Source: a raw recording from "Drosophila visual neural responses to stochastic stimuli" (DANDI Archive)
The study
The authors manipulate ion channel expression in single cell types of the Drosophila motion-detection circuit and ask how the timing of the inputs to the direction-selective T4 and T5 cells relates to their speed tuning. T4 receives excitation from Mi1 and Tm3 and inhibition from Mi4 and the amacrine cell CT1.

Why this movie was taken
It is one of many recordings of neurons in this circuit, from control and manipulated flies, collected to measure their responses to visual stimuli. Here a living female fly carries RNAi against the calcium channel cacophony in Mi1. Mi1 neurons in the optic lobe express GCaMP6f (brighter when calcium rises) and are imaged by two-photon microscopy at 930 nm. One grey panel shows fluorescence. The clip is an excerpt, 0 to 59.69 s, 195 frames, each averaging 4 raw frames, about 0.31 s apart (assuming the stated 13 Hz; the series header says 3 Hz, taken to be an error). Fast changes are therefore blurred. Frames appear already motion-corrected, which can leave black margins and jumps; bleaching is not corrected. Smoothing is 1 px and contrast is fixed. What the fly saw during this clip is not stored; stripes or uniform flicker are probably stray stimulus light. Scale and orientation are not recorded. The clip was not chosen for its content and may be uneventful.

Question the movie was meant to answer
Does Mi1 calcium fluorescence change over time in this cacophony-RNAi fly during a visual stimulus session and, if so, where and with what time course?

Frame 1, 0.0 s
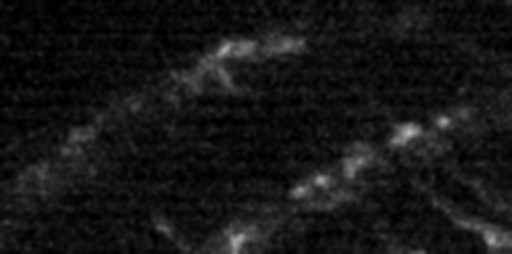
Mi1 is a columnar neuron of the medulla, with one cell serving each point in visual space and arbors stacked mainly in layers M1, M5 and M9-10. From other work, light reduces glutamate release from the photoreceptor target L1. This relieves inhibition of Mi1, so Mi1 depolarizes to brightening, and its terminals in M10 release acetylcholine onto T4. Depolarization opens voltage-gated calcium channels, including cacophony, the Cav2-type channel that normally drives vesicle release. Knocking it down by RNAi should therefore weaken or reshape Mi1 output, but GCaMP6f reports the calcium itself, so a small signal here could mean less calcium entry rather than less voltage change. How complete the knockdown is cannot be seen.

At this first moment the Mi1 arbors carry uneven GCaMP6f signal in two roughly parallel bands, probably two medulla strata, though I cannot assign layers without an orientation. One band holds separate bright clumps, likely the arbors or varicosities of neighbouring columns, while the other is more continuous and dims along one end. Thin neurites run off both bands. Brightness also depends on expression and focal depth, so this is only a baseline: a bright clump is not yet evidence of an active cell.

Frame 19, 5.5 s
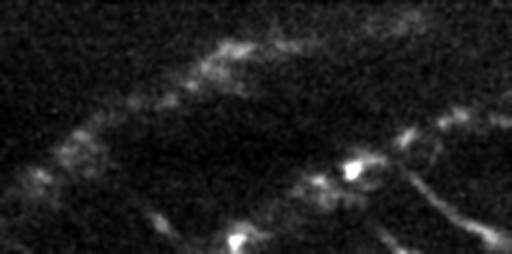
Mi1 arbors brighten from 4.6 s just as the background light changes character, the first sign of a stimulus-linked calcium rise. Until 4.3 s the background is even and striped, probably steady screen light beating against the scan. From 4.6 s the striping goes and the background starts to fluctuate. Compared with 1.2 to 4.3 s, the continuous band is about 1.7 times brighter by 4.9 to 5.5 s, while most of the varicose band changes only slightly. Flickering light would excite an ON cell repeatedly, through residual cacophony or other channels. One onset cannot prove this.

The strongest local change is one varicose clump, which rises nearly threefold and becomes the brightest there. A long neurite beside it roughly doubles. Calcium in one cell's arbor and neurite could do both, but so could both moving into focus.

Movement certainly contributes. Both bands and the neurites dim at 0.9 and 2.8 s while the background stays steady, and different stretches of neurite come into view by 4.6 to 5.5 s. Adult Mi1 processes cannot remodel in a second, so different depths of the same arbors are being sampled.

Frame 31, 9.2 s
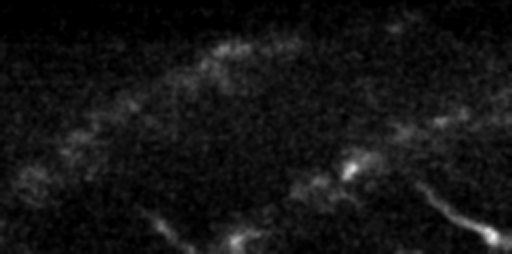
Mi1 arbors hold their raised signal while the background light keeps fluctuating, then lose more than half of it by 9.2 s. The continuous band stays high from 5.8 to 8.3 s, and the varicose band peaks near 8.0 s. The background is brightest at 7.4 s and settles lower from 8.6 s, as the arbors fall. A calcium rise driven by bright episodes and decaying after them fits this order, with Mi1's expected ON sign.

The long neurite does not follow the arbors: it is dim at 6.8 and 7.4 s, bright at 8.6 s and still bright at 9.2 s when nearly all arbors are faint. One global fade therefore does not explain the fall, although the outlines do blur. The dark upper part of the 9.2 s frame is lower background light during part of the scan, so it is not evidence of brain movement.

The clump that was brightest at 5.5 s dims at 6.8 s and recovers by 7.4 s while changing shape, so that dip could be focus.

At 8.6 s a thin fibre from between the bands meets a neighbouring clump. It is probably an Mi1 axon, which supports reading the bands as two strata linked by columnar cells.

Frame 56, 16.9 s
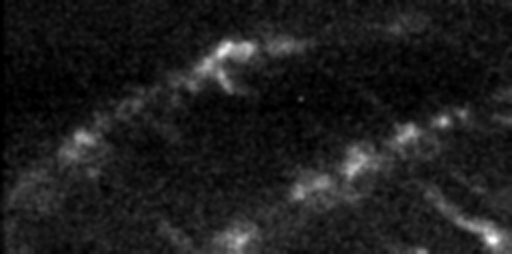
Mi1 arbors fall to a low level while the light is steady and brighten again soon after it begins to fluctuate, repeating the earlier pattern. Striping is back from about 9.5 to 14.5 s with an even background, and the continuous band averages about half its preceding level. The varicose band keeps its outlines but also stays modest. Steady light would let an ON cell's calcium settle, and that is the simplest reading.

The background fluctuates from 14.8 s and the continuous band gains signal at once. It darkens to 16.3 s, then jumps at 16.6 s. The continuous band roughly doubles from 16.3 to 16.9 s, with most of the gain one frame after the light, and the varicose clumps rise too. A rise about 0.3 s after brightening has the sign and speed expected of Mi1 reported by GCaMP6f. Focus also changes, because the side branch sharpens while a small neurite near the varicose band fades, so the size of the calcium part is uncertain.

The thin fibre reaching a varicose clump recurs faintly at 10.5 s, consistent with an Mi1 axon linking the strata.

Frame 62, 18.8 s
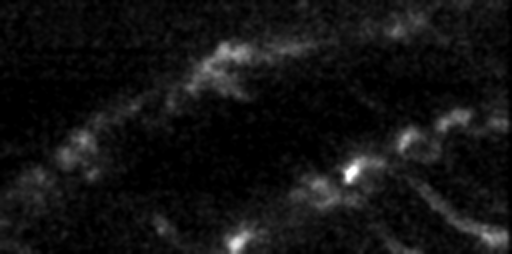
Two Mi1 clumps in the varicose band brighten in turn while the background light is falling, so this is not the simple ON pattern. One brightens by 18.2 s and the second from 18.5 s, yet the background drops from 16.9 s to its lowest at 18.8 s. The continuous stratum stays bright but uneven. Sustained calcium from the earlier bright episode could keep arbors high, but it would not by itself make clumps rise in dimming light.

Focus explains these two better. Both become more compact as they brighten, the clump between them blurs, and the long neurite appears doubled at 18.5 s, so the brain probably moved within that averaged frame. A column-specific calcium rise remains possible.

At 17.8 s a thin fibre from between the bands reaches a varicose clump, and another process leaves its far side, parallel to the long neurite. If the outer processes are cell-body fibres, which leave Mi1 beyond the distal medulla, the varicose band is the more distal stratum, perhaps M1. Mi1 also branches in M5, so they could instead be axons running on to a third stratum outside the view. The orientation stays open.

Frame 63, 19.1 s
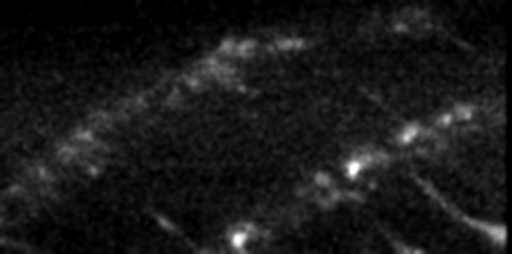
The two brightened Mi1 clumps hold most of their signal at 19.1 s, while the continuous stratum dims slightly. The background was darkest at 18.8 s and rises at 19.1 s, mainly between the strata. A small dip one frame after the darkest moment is what an ON cell's calcium would give, but the change is too small to separate from focus.

Movement accounts for much of the fine detail. The dim clump between the bright ones resolves into small puncta, the long neurite narrows and sharpens, and the continuous stratum turns granular as its side branch breaks into spots. Process detail changing together this quickly fits a shift in sampled depth. The higher background is probably stimulus light, so small increases between the strata should not be read as activity; whether the arbors follow it is the useful test.

The fibres strengthen the columnar picture. A thin process leaves the far end of the continuous stratum into the gap, and another short stretch between the strata sharpens into a line. Both run roughly parallel to the fibre near the varicose clump, as expected of Mi1 axons in neighbouring columns.

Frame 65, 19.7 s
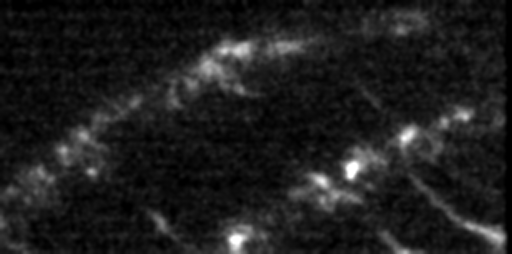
Mi1 arbors in both strata brighten together one frame after the light returns, a pattern that fits a shared ON calcium rise. The background was lowest at 18.8 s and recovered at 19.1 s. By 19.4 s the continuous stratum gains nearly 30 percent and the varicose clumps about as much, and both gain a little more at 19.7 s. The background between the strata falls after 19.1 s, so added stray light does not account for brighter arbors.

Returning focus contributes. The clump between the two bright ones resolves into short arms, the side branch of the continuous stratum reappears as a fine curved process by 19.7 s, and the thin process at its far end is lost by 19.4 s. The long neurite brightens too. Calcium and depth therefore probably change together here.

The two bright clumps show no decay about 0.9 s after 18.8 s. GCaMP6f typically decays substantially over that time after a brief calcium pulse, so sustained or renewed calcium entry, high indicator content or steady focus fits better than one brief transient.

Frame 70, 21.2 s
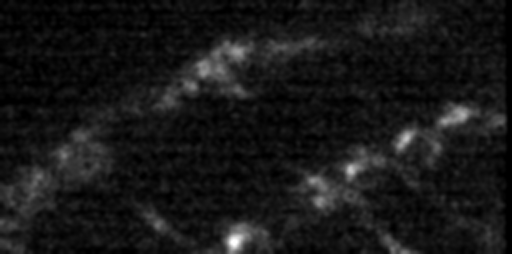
The Mi1 arbors lose signal after the light becomes steady again, as calcium would once flicker stops driving an ON cell. Striping is back from about 20.0 s with an even background. From 19.7 to 21.2 s the continuous stratum falls by about a third. The varicose clump nearer the long neurite falls by almost half, in a large first step and then more gradually. Another bright clump hardly changes.

Movement is superimposed. The dimming clump changes from compact to elongated, and the long neurite fades in pieces from 20.0 s and is almost lost by 21.2 s, with a faint stretch at 20.9 s lying off its earlier course. The neighbouring outer neurite fades and returns between successive frames. The outermost varicose clump brightens and merges by 21.2 s, opposite to the rest.

The fall is therefore partly shared and partly local. Calcium clearance suits its timing and its spread across both strata, while the neurites show that sampled depth also changed. Local bleaching would not explain the gain in the outer clump.

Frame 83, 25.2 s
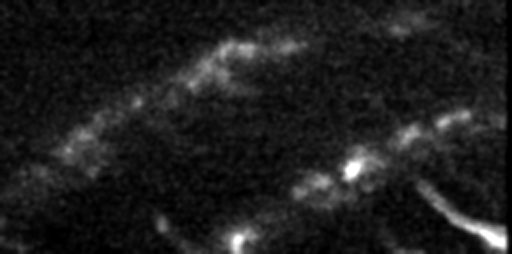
Mi1 processes are sampled at alternating depths under steady light, and then the arbors brighten as the light begins to fluctuate. Striping and an even background last until 24.6 s, so changes before then are unlikely to be driven by this light. The long neurite returns by 21.8 s, is bright at 22.5 s, is lost at 24.6 s and returns thick at 25.2 s. Its neighbour does the opposite, visible at 21.2, 21.8 and 23.4 to 24.6 s but nearly absent at 22.5 and 25.2 s. Calcium would not readily produce such an exchange, so brain movement is the better explanation. The arbors stay unusually bright to 22.5 s for steady light, also probably because of depth.

The rise at 25.2 s has two possible sources. The striping ends by 24.9 s, and over the next frame the continuous stratum gains about 30 percent while one varicose clump reaches well above its 22.5 s level. That repeats the gains near 5 and 15 s and fits calcium entry driven by flicker. The long neurite returns at the same moment, so focus adds to it.

At 22.5 s a fibre in the gap points toward a varicose clump and another process runs outward nearby, consistent with a columnar Mi1 cell.

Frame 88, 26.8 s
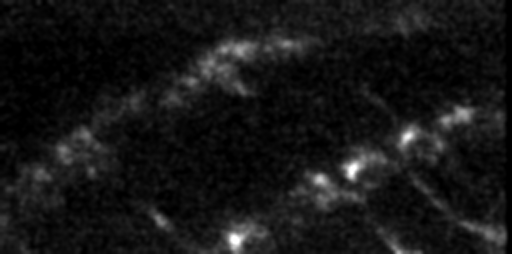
The Mi1 arbors stay bright while the background light is high, then dim gradually after it falls. The background is raised to 26.2 s and lower from 26.5 s. The continuous stratum is nearly level from 25.2 to 26.2 s and loses about a fifth by 26.8 s. Sustained calcium drive followed by GCaMP6f decay fits this.

The neurites follow a different course, so the sampled depth is also sliding. The long outer neurite is thick at 25.2 s, sharpens at 25.5 s, then thins and dims to 26.8 s, starting while the light and arbors are still high. Its neighbour emerges by 25.8 s and is brightest around 26.2 to 26.5 s, repeating their earlier exchange more slowly.

The varicose clump nearest the long neurite becomes compact and brighter by 26.5 s as a loop of fine processes appears beside it, which favours focus for that clump. The brightest clump stays bright for 1.6 s, though saturation could hide small changes.

By 26.8 s a thin fibre crosses the gap to the compact clump. It is probably an Mi1 axon reaching its arbor; whether the neurite ending near the other side belongs to the same cell is not traced.

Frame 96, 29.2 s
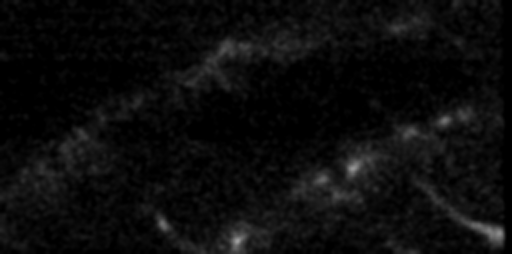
The Mi1 arbors lose signal in both strata as the light dims, the clearest sign so far of a shared fall in calcium. The background drops sharply at 27.4 s and the arbors decline through 28.3 s. Both recover at 28.6 s. The background is then at its darkest at 28.9 and 29.2 s, and the continuous stratum falls from 28.6 to 29.2 s to about half. An ON cell hyperpolarizing in the dark, with GCaMP6f decaying over a few tenths of a second, would do this.

Movement does not explain all of it. At 28.9 s the long neurite and gap fibre are sharp, yet the compact clump is dimmer than at 26.8 s. Its loop of fine processes is missing, so the depths are not identical. Blurring at 28.0 s and the near loss of the neighbouring outer neurite at 27.7 s show that the brain also shifted.

The gap fibre, clump and long neurite line up at 28.9 s, consistent with the two strata being joined by columnar cells. The thin process at the continuous stratum's far end also returns, probably a neighbouring column's axon.

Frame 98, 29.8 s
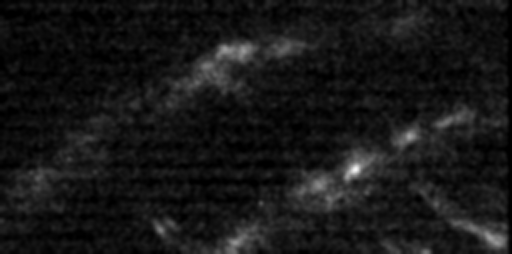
The Mi1 arbors recover in both strata about 0.3 s after the light returns, as an ON response would. The background comes back from its darkest level at 29.5 s while the arbors are still faint. By 29.8 s the continuous stratum has gained about 70 percent and the varicose clumps about half. The fall before it and this recovery both follow the light with Mi1's expected sign, so a shared calcium change is more likely than movement alone. Residual cacophony or other calcium channels could carry it.

The brain did move as well. The long outer neurite seems to split, and the small neurite near the varicose band doubles, so those processes shifted during that averaged frame. The fine side branch of the continuous stratum also becomes a broader patch. Motion blur would tend to dim and spread an arbor, so it does not readily produce the gain.

Striping returns at 29.8 s with an even background. The light then looks steady, and the recovery seen here is best tied to its return from dark to that level, rather than to the stripes themselves.

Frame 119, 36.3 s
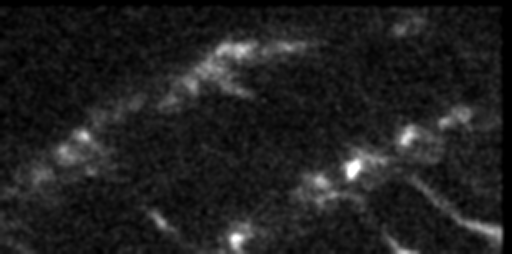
The Mi1 arbors stay low while the light is steady and brighten broadly once it fluctuates, as they did near 5, 15 and 25 s. Striping lasts from 29.8 to about 34.5 s, and the continuous stratum is weakest then. From 34.8 s the striping is gone and this stratum climbs steadily, nearly doubling by 36.3 s. One varicose clump brightens strongly too. The last and largest step comes as the background itself rises at 36.0 and 36.3 s. Calcium driven by flicker around a similar mean light level is the best reading, and its sign is ON.

Focus adds to the gain. The side branch sharpens, a compact pair of spots appears at the other end of the continuous stratum, and a faint loop of fine processes returns beside a varicose clump. Some varicose clumps had already recovered unevenly by 34.2 s under steady light, which is probably depth.

At 32.0 s a gap fibre meets a varicose clump and another process leaves its far side, as at 17.8 s. The repeat strengthens the reading of one Mi1 cell crossing this stratum; the outward process may be a cell-body fibre or an axon to a further stratum.

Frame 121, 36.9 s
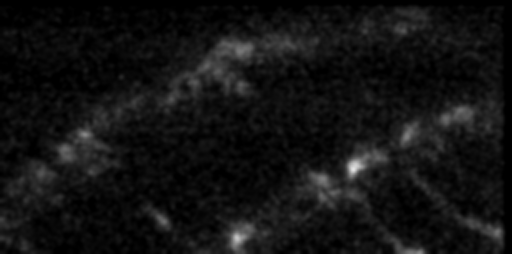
The Mi1 arbors lose much of their gain as the light dims, in both strata, which fits a calcium fall with ON sign. The background drops by nearly half at 36.6 s and again slightly at 36.9 s. Over the same 0.6 s the continuous stratum falls by about a third and the varicose clumps by nearly as much. The continuous stratum lags, losing more at 36.9 s than at 36.6 s, as slower indicator decay would allow.

Depth also changes. By 36.6 s the long outer neurite has nearly gone and the loop of fine processes beside a varicose clump is lost, while the side branch of the continuous stratum persists. By 36.9 s the branch breaks up, yet the long neurite faintly returns on its old course. The brightest clump drops by 36.6 s and then roughly holds, so the fall is not uniform across columns.

At 36.9 s the neighbouring outer neurite can be followed as a thin process almost to a varicose clump, supporting a link between that neurite and an Mi1 arbor.

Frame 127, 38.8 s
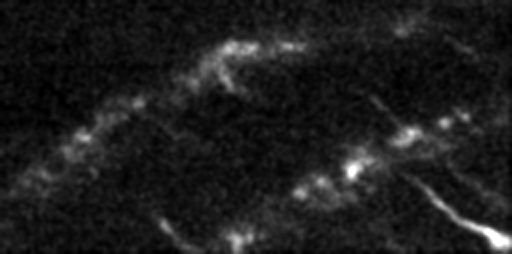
The Mi1 arbors in both strata brighten sharply at 38.8 s, one frame after the light rises, another likely ON response. The background steps up at 38.5 s. The arbors blur and dip in that frame, then both strata gain about 60 percent by 38.8 s. The varicose clump that brightens most does so between these two frames, fast enough for GCaMP6f.

Movement affects the same step. The blur at 38.5 s suggests a shift, and a gap fibre reaching the brightening clump appears at 38.8 s. Part of the gain is therefore return to focus, and only the timing shared with the light argues for calcium.

Earlier changes look more like depth. The long neurite strengthens from 37.2 to 38.2 s while its neighbour fades, repeating their exchange. The continuous stratum brightens over the same second as its side branch narrows into a distinct process, with only modest change in the background.

A faint process also emerges beyond the varicose clump, parallel to the long neurite. This again suggests that one Mi1 cell crosses this stratum, with the long neurite belonging to a neighbour.

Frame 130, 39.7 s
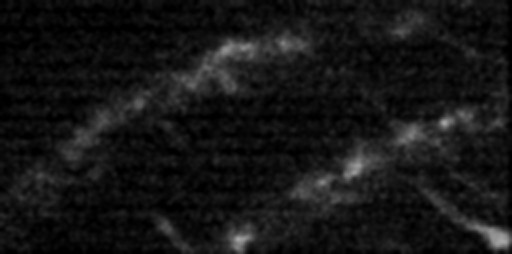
The Mi1 arbors lose signal in both strata as the light falls, with movement changing individual processes. The background is high at 38.8 and 39.1 s and drops at 39.4 s. The continuous stratum and varicose clumps change little at 39.1 s, lose about a fifth at 39.4 s and then hold. That timing suits falling calcium in an ON cell, although one step within one frame could also be focus.

The brightest varicose clump dims earlier, by 39.1 s while the light is still high, and the long neurite dims with it, so that part is probably depth. The neurite turns broad and soft at 39.7 s, as a defocused process would.

The clump that rose most at 38.8 s stays bright at 39.1 s, then falls through 39.7 s, as GCaMP6f could. Its gap fibre fades with it and its outline spreads, so focus contributes there too.

Striping returns at 39.7 s, after most of the dimming. It marks the return of steady light, and one frame is too short to show how the arbors settle.

At 39.4 s the neighbouring outer neurite bends toward the varicose band, supporting its connection to an Mi1 arbor.

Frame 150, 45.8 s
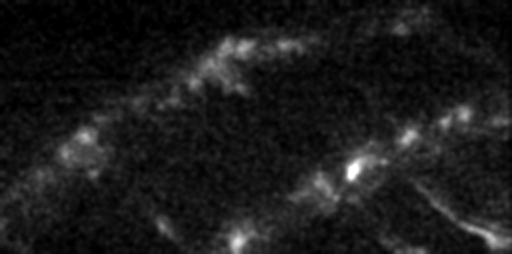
The Mi1 arbors stay dim through most of a steady-light period and then brighten when the light begins to fluctuate, repeating the earlier cycles. Striping lasts from 39.7 to about 44.6 s. From 44.9 to 45.8 s, with the striping gone, the continuous stratum nearly doubles and one varicose clump rises about twofold, well beyond its neighbours. The change of light comes first, so calcium entry driven by flicker, through residual cacophony or other channels, is a good explanation.

Depth changes are real as well. At 41.8 s both strata are faint while the outermost varicose clump and two outer neurites are bright. The long neurite then fades by 42.8 to 43.7 s as its neighbour appears, and the continuous stratum partly recovers, all under steady light. At 45.8 s a short curved process also resolves beside the bright clump. The long neurite is brighter too, which could be focus or calcium in the same cell.

At 40.6 s a gap fibre, varicose clump and outward process line up, now clearly visible together. This is the best view so far of one Mi1 cell crossing the stratum; whether the outward part is a cell-body fibre or an axon is unresolved.

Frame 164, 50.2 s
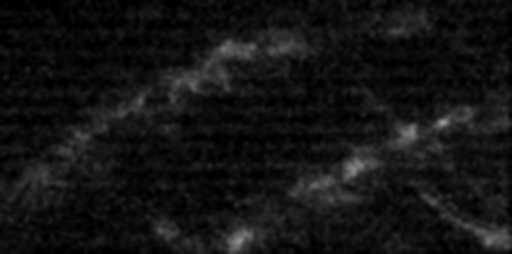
The Mi1 arbors stay bright for as long as the light fluctuates and drop when it turns steady, the longest sustained rise so far. The continuous stratum is high from 46.2 to 48.6 s, and the candidate clump of 45.8 s stays bright for about 2.8 s beside a persistent long neurite. Repeated ON drive would keep calcium raised like this, although parts of that clump saturate and could hide changes. A brief dark moment at 46.8 s produces no clear dip, so the arbors do not follow every fluctuation.

Depth also matters. The next clump brightens at 47.4 s, dips at 48.0 s and recovers by 48.6 s while changing shape. By 49.5 s the candidate clump is dim and elongated, a varicosity farther along the band brightens and another outer neurite appears.

Striping is clear at 50.2 s, when both strata dim together; the continuous stratum loses about a third from 49.8 s. Some of the fall began before the stripes. The end of flicker explains the common drop, and depth the local differences.

The recurring gap fibre points to the middle clump, again suggesting an Mi1 axon.

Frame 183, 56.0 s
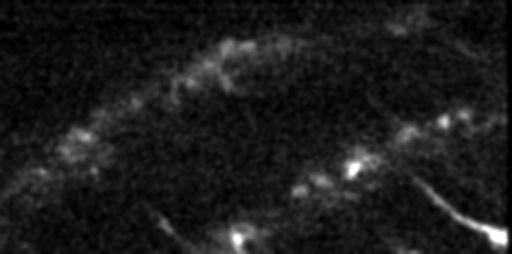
The Mi1 strata settle low under steady light and rise when fluctuation resumes, with ON sign. Striping lasts from 50.2 to about 54.5 s, while the continuous stratum is faint. From 54.8 s the striping is gone. One mid-band clump brightens in that frame and the continuous stratum gains about a third by 55.1 s. Both dim at 55.7 s, when the background darkens, and recover at 56.0 s as it brightens, so the arbors follow the light within this period too. The average background is similar with and without stripes, so stripe loss should be read as a change from steady to flickering light, not as darkness.

Depth still shapes single processes. The outermost varicose clump brightens between 51.1 and 52.0 s and stays bright for about 4 s under mostly steady light. The long neurite is faint and broad until 54.5 s, then narrows to a sharp process by 56.0 s as the continuous stratum's side branch resolves. Calcium in the neurite could add to its gain, but the sharpening is focus.

The calcium reading is strongest where both strata change with the light and weakest for the outermost clump.

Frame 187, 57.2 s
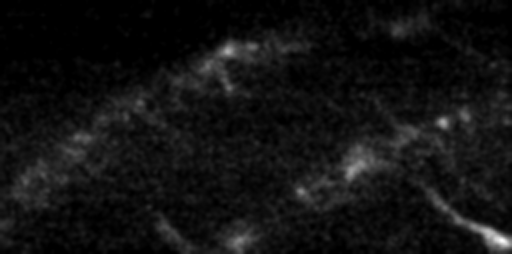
The Mi1 arbors dip, recover and dip again within 1.2 s, and the sequence follows the fluctuating light about one frame later. The background is low at 56.3 s and the arbors dip at 56.3 to 56.6 s. It is higher at 56.6 s and both strata gain at 56.9 s, the continuous stratum by about a quarter. It is low again at 57.2 s, when both strata fall by about a third. This is the order expected of an ON cell reported by GCaMP6f, although each step is only one frame.

Movement is present in the same frames. At 56.6 s the long neurite appears doubled and the arbors smear, and at 56.9 s the neurite and the continuous stratum's side branch sharpen, so focus helps the recovery. The mid-band clump that was bright at 56.0 s drops in one step and only partly recovers with a broader outline, while two small varicosities stay bright. That difference between columns is probably depth.

By 57.2 s a gap fibre reaches a varicose clump, and at 56.9 s a faint process lies beyond this clump, parallel to the long neurite, again consistent with one Mi1 cell crossing the stratum.

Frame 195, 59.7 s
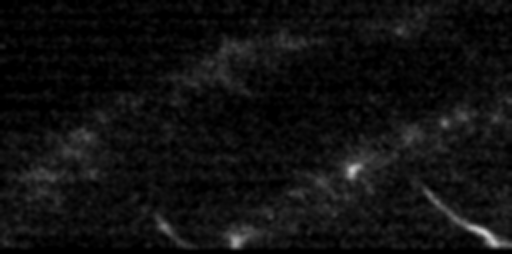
The Mi1 arbors still follow the fluctuating light, but at a lower level than in earlier cycles. The background is bright at 58.5 to 58.8 s and dark at 59.1 s. The continuous stratum rises by 58.8 s, slips at 59.1 s and falls by a third at 59.4 s. Movement is superimposed: at 57.5 s the long neurite splits and the arbors blur, and by 58.8 s the side branch and a gap fibre have regained detail. The lower level could reflect a new depth, bleaching or weaker calcium.

At 59.7 s the neurite and one compact varicose clump recover while the continuous stratum stays faint. Calcium could differ between strata, but so could depth.

Striping returns faintly at 59.7 s. Over the clip, about 5 s of steady striped light has alternated with about 5 s of fluctuating light. The continuous stratum and one varicose clump were brighter on average in the fluctuating periods, with the period near 20 to 25 s the weakest contrast. Within those periods both strata tended to brighten about 0.3 s after the background, whereas the long neurite did not. A light-driven ON calcium signal therefore probably survives in this fly, but how much cacophony loss changed it cannot be judged.

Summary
Mi1 is a columnar medulla neuron that depolarizes to brightening and excites T4 with acetylcholine. Cacophony normally admits calcium that drives this release. The movie shows GCaMP6f-labelled Mi1 arbors in two bands, probably two strata, with thin fibres between and outside them.

The background light reveals a stimulus rhythm. About 5 s of steady, striped light alternates with about 5 s of fluctuating light throughout, at a similar mean level. Fluctuation begins near 4.6, 14.6, 24.6, 34.8, 44.8 and 54.7 s. The continuous stratum averages about 1.5 times brighter in its more responsive parts during fluctuation, and one varicose clump about 1.6 times; other varicose clumps change little on average. The arbors stayed bright into the steady period until about 22.5 s, and the last cycle was weak. Within fluctuating periods, arbors in both strata tend to brighten about 0.3 s after the background does, for example at 16.9, 29.8 and 38.8 s, and to dim after it darkens, as at 29.2 s.

Brain movement is superimposed. Outer neurites exchange with each other, as at 21 to 27 s, and appear doubled or split at 18.5, 29.8, 56.6 and 57.5 s.

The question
Yes, probably. Mi1 fluorescence changes in both strata on two time scales: a raised level lasting most of each 5 s fluctuating period, and changes that follow the background within one or two frames. The correlation between background and arbors is about 0.5 at a lag of one frame and near zero or slightly negative one frame before. It is clearest in the first four fluctuating periods. The long neurite does not show that lag, so shared movement or stray light is a poor explanation. The sign is ON, as known for Mi1 (PMC6845231). Another cacophony-RNAi fly and two flies with altered slowpoke show the same lag. A control fly, shown 2 s background steps, gives ON transients that peak within about 0.3 s and mostly decay within about 1.5 s. That stimulus differs, so amplitudes cannot be compared. The screen record is missing, the light is inferred from background, depth changes affect every amplitude, and the averaging blurs fast kinetics. The clip suggests that light-driven calcium survives in Mi1 but does not measure the effect of cacophony loss or the completeness of the knockdown.

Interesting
1. Arbors follow the light with ON sign despite cacophony RNAi. Residual cacophony or other calcium channels could carry this. Confidence is moderate. Stimulus-triggered averages with the same stimulus in control and knockdown flies, a calcium-insensitive red marker and a measure of knockdown would test it.

2. Mean signal rises during fluctuation although mean light does not. Rectified ON responses, adding up faster than calcium clears, would do this. The rise is uneven: strong in much of the continuous stratum, one varicose clump and the long neurite beside it, weak in other clumps. Columns or compartments may differ, but stimulus-linked movement could mimic it. Confidence is low to moderate. Volumetric two-colour imaging would test it.

3. A gap fibre, varicose clump and outward process aligned repeatedly, most clearly at 40.6 s, probably one Mi1 cell crossing a stratum. The outward process may be a cell-body fibre, making this stratum M1, or an axon, making it M5. Confidence is moderate for one cell and low for the layer. Sparse labelling with a z-stack would settle it.

